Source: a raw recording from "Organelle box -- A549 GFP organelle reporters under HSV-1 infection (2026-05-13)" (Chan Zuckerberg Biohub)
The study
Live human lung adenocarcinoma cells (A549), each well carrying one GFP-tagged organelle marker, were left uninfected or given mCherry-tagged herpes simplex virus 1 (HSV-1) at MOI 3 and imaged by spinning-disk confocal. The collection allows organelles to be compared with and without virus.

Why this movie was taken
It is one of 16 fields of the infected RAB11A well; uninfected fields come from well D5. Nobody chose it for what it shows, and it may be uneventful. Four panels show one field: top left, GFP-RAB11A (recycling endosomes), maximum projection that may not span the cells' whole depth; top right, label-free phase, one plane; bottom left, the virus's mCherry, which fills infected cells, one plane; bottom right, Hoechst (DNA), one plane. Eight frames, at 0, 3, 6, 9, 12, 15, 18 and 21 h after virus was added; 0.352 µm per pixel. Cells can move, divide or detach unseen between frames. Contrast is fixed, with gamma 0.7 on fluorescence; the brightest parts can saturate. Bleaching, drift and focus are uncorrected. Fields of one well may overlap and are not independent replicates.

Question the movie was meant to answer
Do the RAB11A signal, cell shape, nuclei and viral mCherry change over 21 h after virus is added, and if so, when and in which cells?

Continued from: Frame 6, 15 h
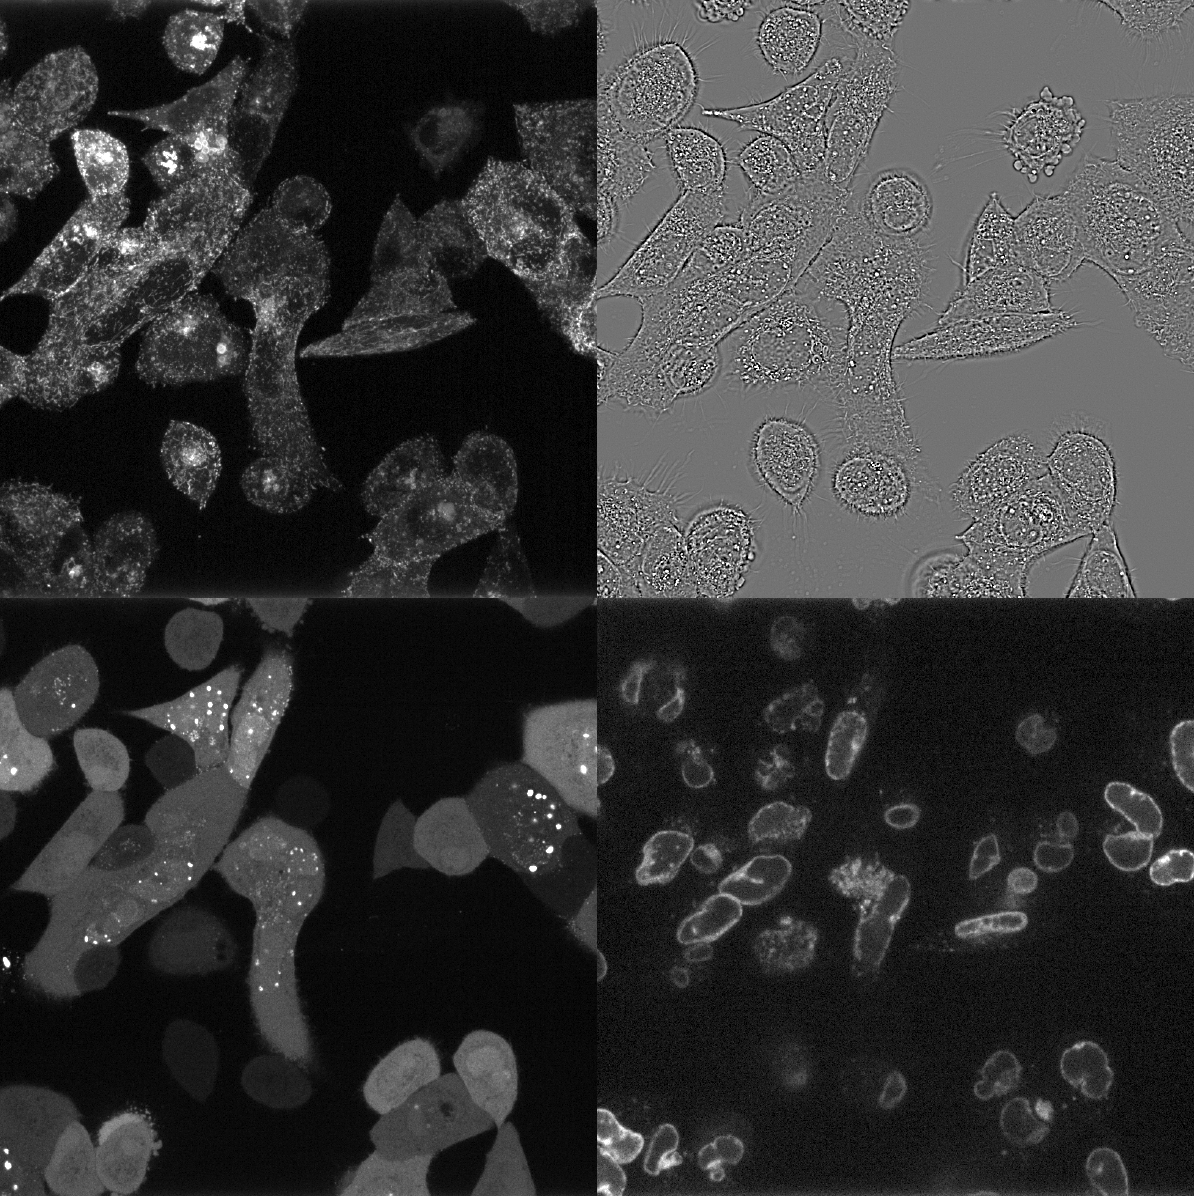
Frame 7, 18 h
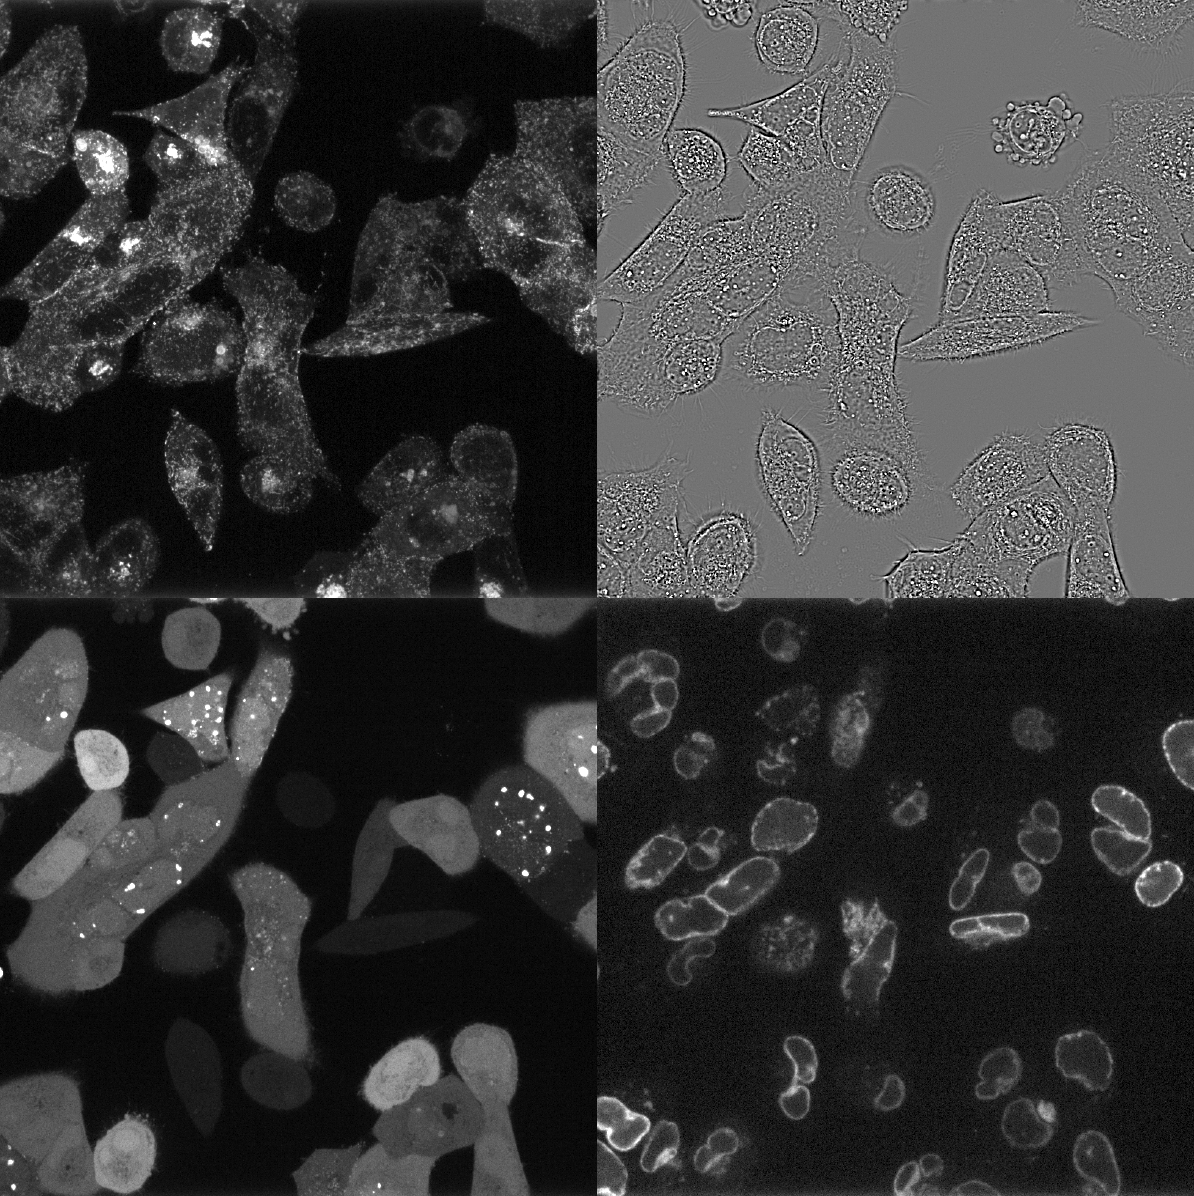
Viral protein output keeps rising in late starters between 15 and 18 h. The almond-shaped cell, now rounded, brightens most, more than doubling, and the long spindle cell beside the central cell, dark at 15 h, shows its first faint mCherry. The central and elongated cells level off, though the early spindle and wedge cells still climb by a quarter or more. The almond cell's neighbour now carries about twice the elongated cell's level, so their near match at 15 h was separate expression, not fusion. The two dim cells bordering the elongated cell now nearly match it; their outlines remain visible, so their own expression may have caught up.

The central cell pulls in its upper end by roughly 15 to 20 µm and leaves the round cell above it isolated. Its bright cytoplasmic bodies become fewer and dimmer, weakening the idea of progressive build-up for assembly; turnover, dispersal or a changed focal plane could explain it. Its clumped Hoechst persists, which favours real chromatin disruption.

RAB11A membranes pack into larger, brighter juxtanuclear bodies in several cells, including the almond cell and one formerly dim neighbour. Both also gain mCherry, suggesting endosome clustering or trapped recycling, though rounding adds thickness.

The lower cell's blebs subside and the dim lower spindle re-elongates, so neither change was terminal. The mCherry-negative cell still blebs.

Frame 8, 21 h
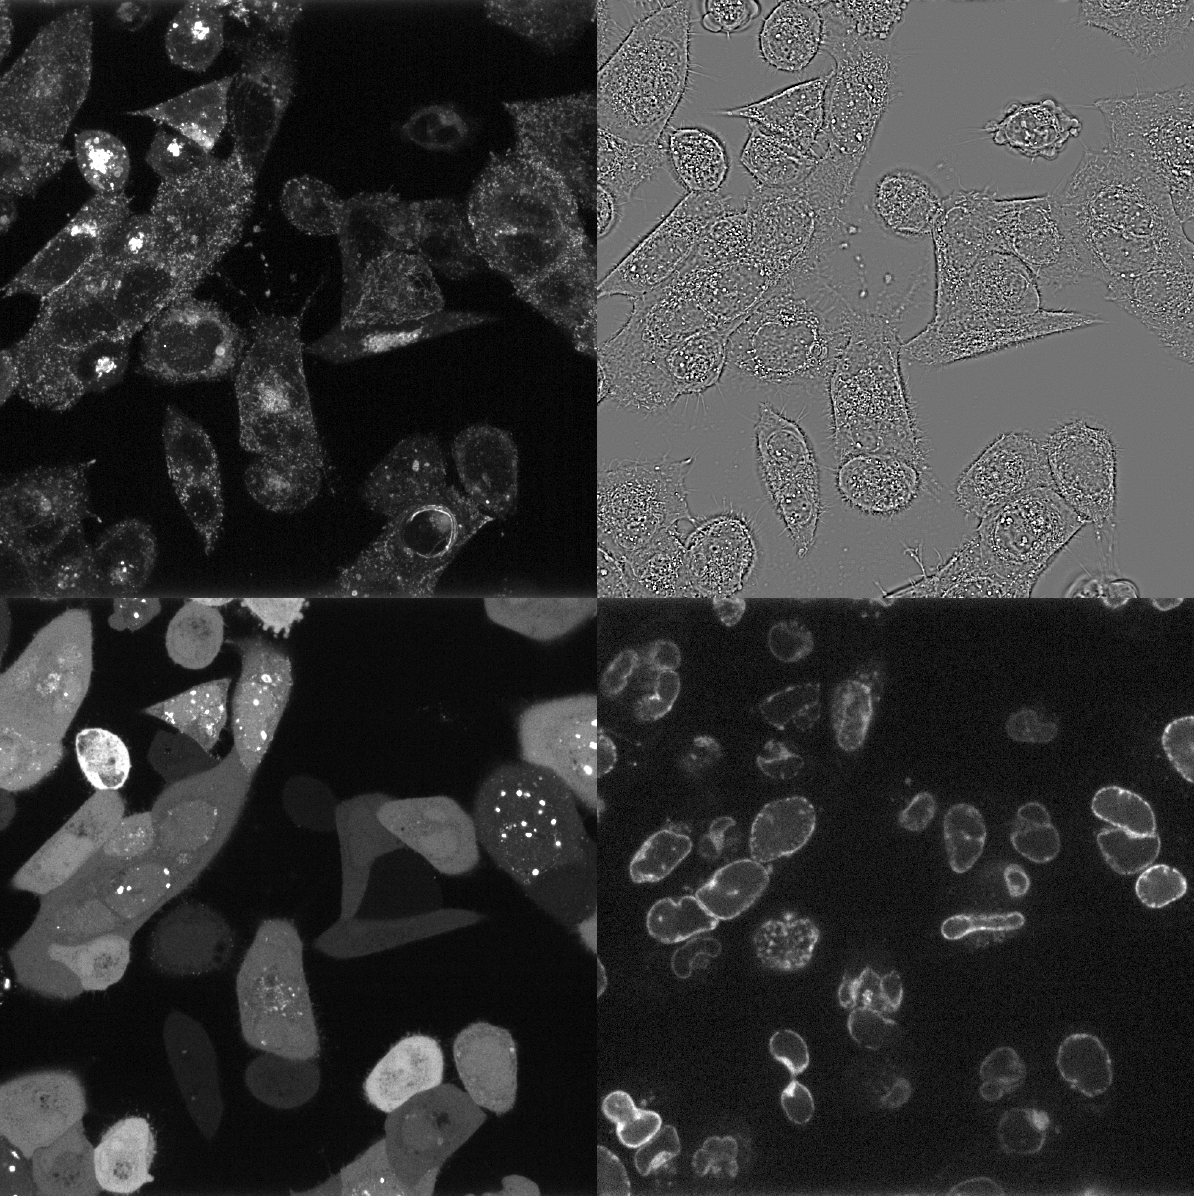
By 21 h infected cells keep diverging rather than reaching one endpoint. The rounded almond cell makes the most viral protein, now saturating in a rim around darker inclusions. Both cells bordering the elongated cell overtake it in mCherry behind sharp boundaries, so their near match at 18 h was not fusion. Conversely, the slender, formerly triangular cell and the long spindle beneath it, nearly threefold apart at 18 h, now differ little and appear continuous, while the darker cell between them stays unmixed. Fusion is plausible, but contact with matched expression could look alike.

RAB11A membranes in that spindle condense from scattered arrays into a compact bright cluster over the same interval. In the formerly vacuolated lower cell they form a ring that follows the nuclear outline, probably membrane collected around the nucleus. The central cell retracts its upper end further, leaving RAB11A-positive fragments, and its Hoechst stays abnormal, now lobed. The mCherry-negative cell's blebs flatten and its nucleus is not condensed, so it may not be dying. Retraction still has not emptied the field: cells cover about 71% of it, whereas uninfected sheets have become nearly confluent.

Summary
RAB11A endosomes normally recycle membrane to the cell surface, while HSV-1 takes over the nucleus to copy its genome and then uses cytoplasmic membranes for assembly. At 0 and 3 h the cells made no detectable viral protein. By 6 h a few did, led by a spindle-shaped, a wedge-shaped and a lower-border cell; the first two already had chromatin rims. By 12 h about 25 of 29 measured nuclei carried mCherry, at very unequal levels. Rimmed nuclei and irregular intranuclear mCherry fit enlarging replication compartments pushing host DNA aside. From 15 h those patches gave way to compact bodies, mostly at the nuclear margin in the elongated cell and partly cytoplasmic in the central cell. Late starters kept catching up to 21 h.

The sheet shrank steadily from about 84% of the field at 3 h to 66% at 12 h, then held near 70%, and many infected cells stayed attached. Later rounding was often reversible. RAB11A membranes took several routes: scattered puncta, fine linear arrays, swollen bodies and, from 12 h, intense compact clusters in a subset.

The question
Yes for viral mCherry, nuclei and cell shape; partly for RAB11A. mCherry: none at 0–3 h, few cells at 6 h, about a dozen at 9 h, nearly all by 15 h. Strongly rimmed nuclei rise from about 10% at 6 h to over 40% at 18–21 h; the same measure found none in three uninfected fields. Cell shape changes from 6 h, often before mCherry: this field and two others of the infected well retract, while the three uninfected sheets spread to near confluence. That associates retraction with infection, although one well of each cannot exclude a well difference. RAB11A becomes more unevenly concentrated in all three infected fields and stays steady in the uninfected ones, but the pattern does not track mCherry in individual cells, and rounding also concentrates signal in a projection. Overall RAB11A dimming occurs in both wells, so at least part of it is not viral.

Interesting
1. RAB11A membranes condense in a small round cell at 15 h, and stay condensed at 21 h, while its mCherry remains low. Recycling may stall before abundant viral protein appears, or independently of it. Confidence is moderate for the mismatch and low for cause. Test with transferrin recycling, a centrosome marker and cells rounded without virus.

2. The granular cell beside the central cell carries swollen RAB11A bodies from 6 h, approximately matched by mCherry-free holes from 9 h; its mCherry levels off low after 12 h and its Hoechst becomes speckled. The bodies may be swollen endosomal lumens in a cell that restricts infection. Confidence is moderate for vacuoles and low for restriction. Test with lysosome and EEA1 markers, ICP4 and ICP8 staining, and electron microscopy.

3. Some neighbours seem to fuse. Two distinct cells at 6 h become the binucleate central cell by 9 h, and a dark cell reaches the elongated cell's exact level by 12 h, while bordering cells pass that level behind sharp edges. Selective fusion is likely, though overlap during unseen movement is not excluded. Confidence is moderate. Test with a membrane dye, dye-transfer or mixed-label cells, and gB-deficient virus.

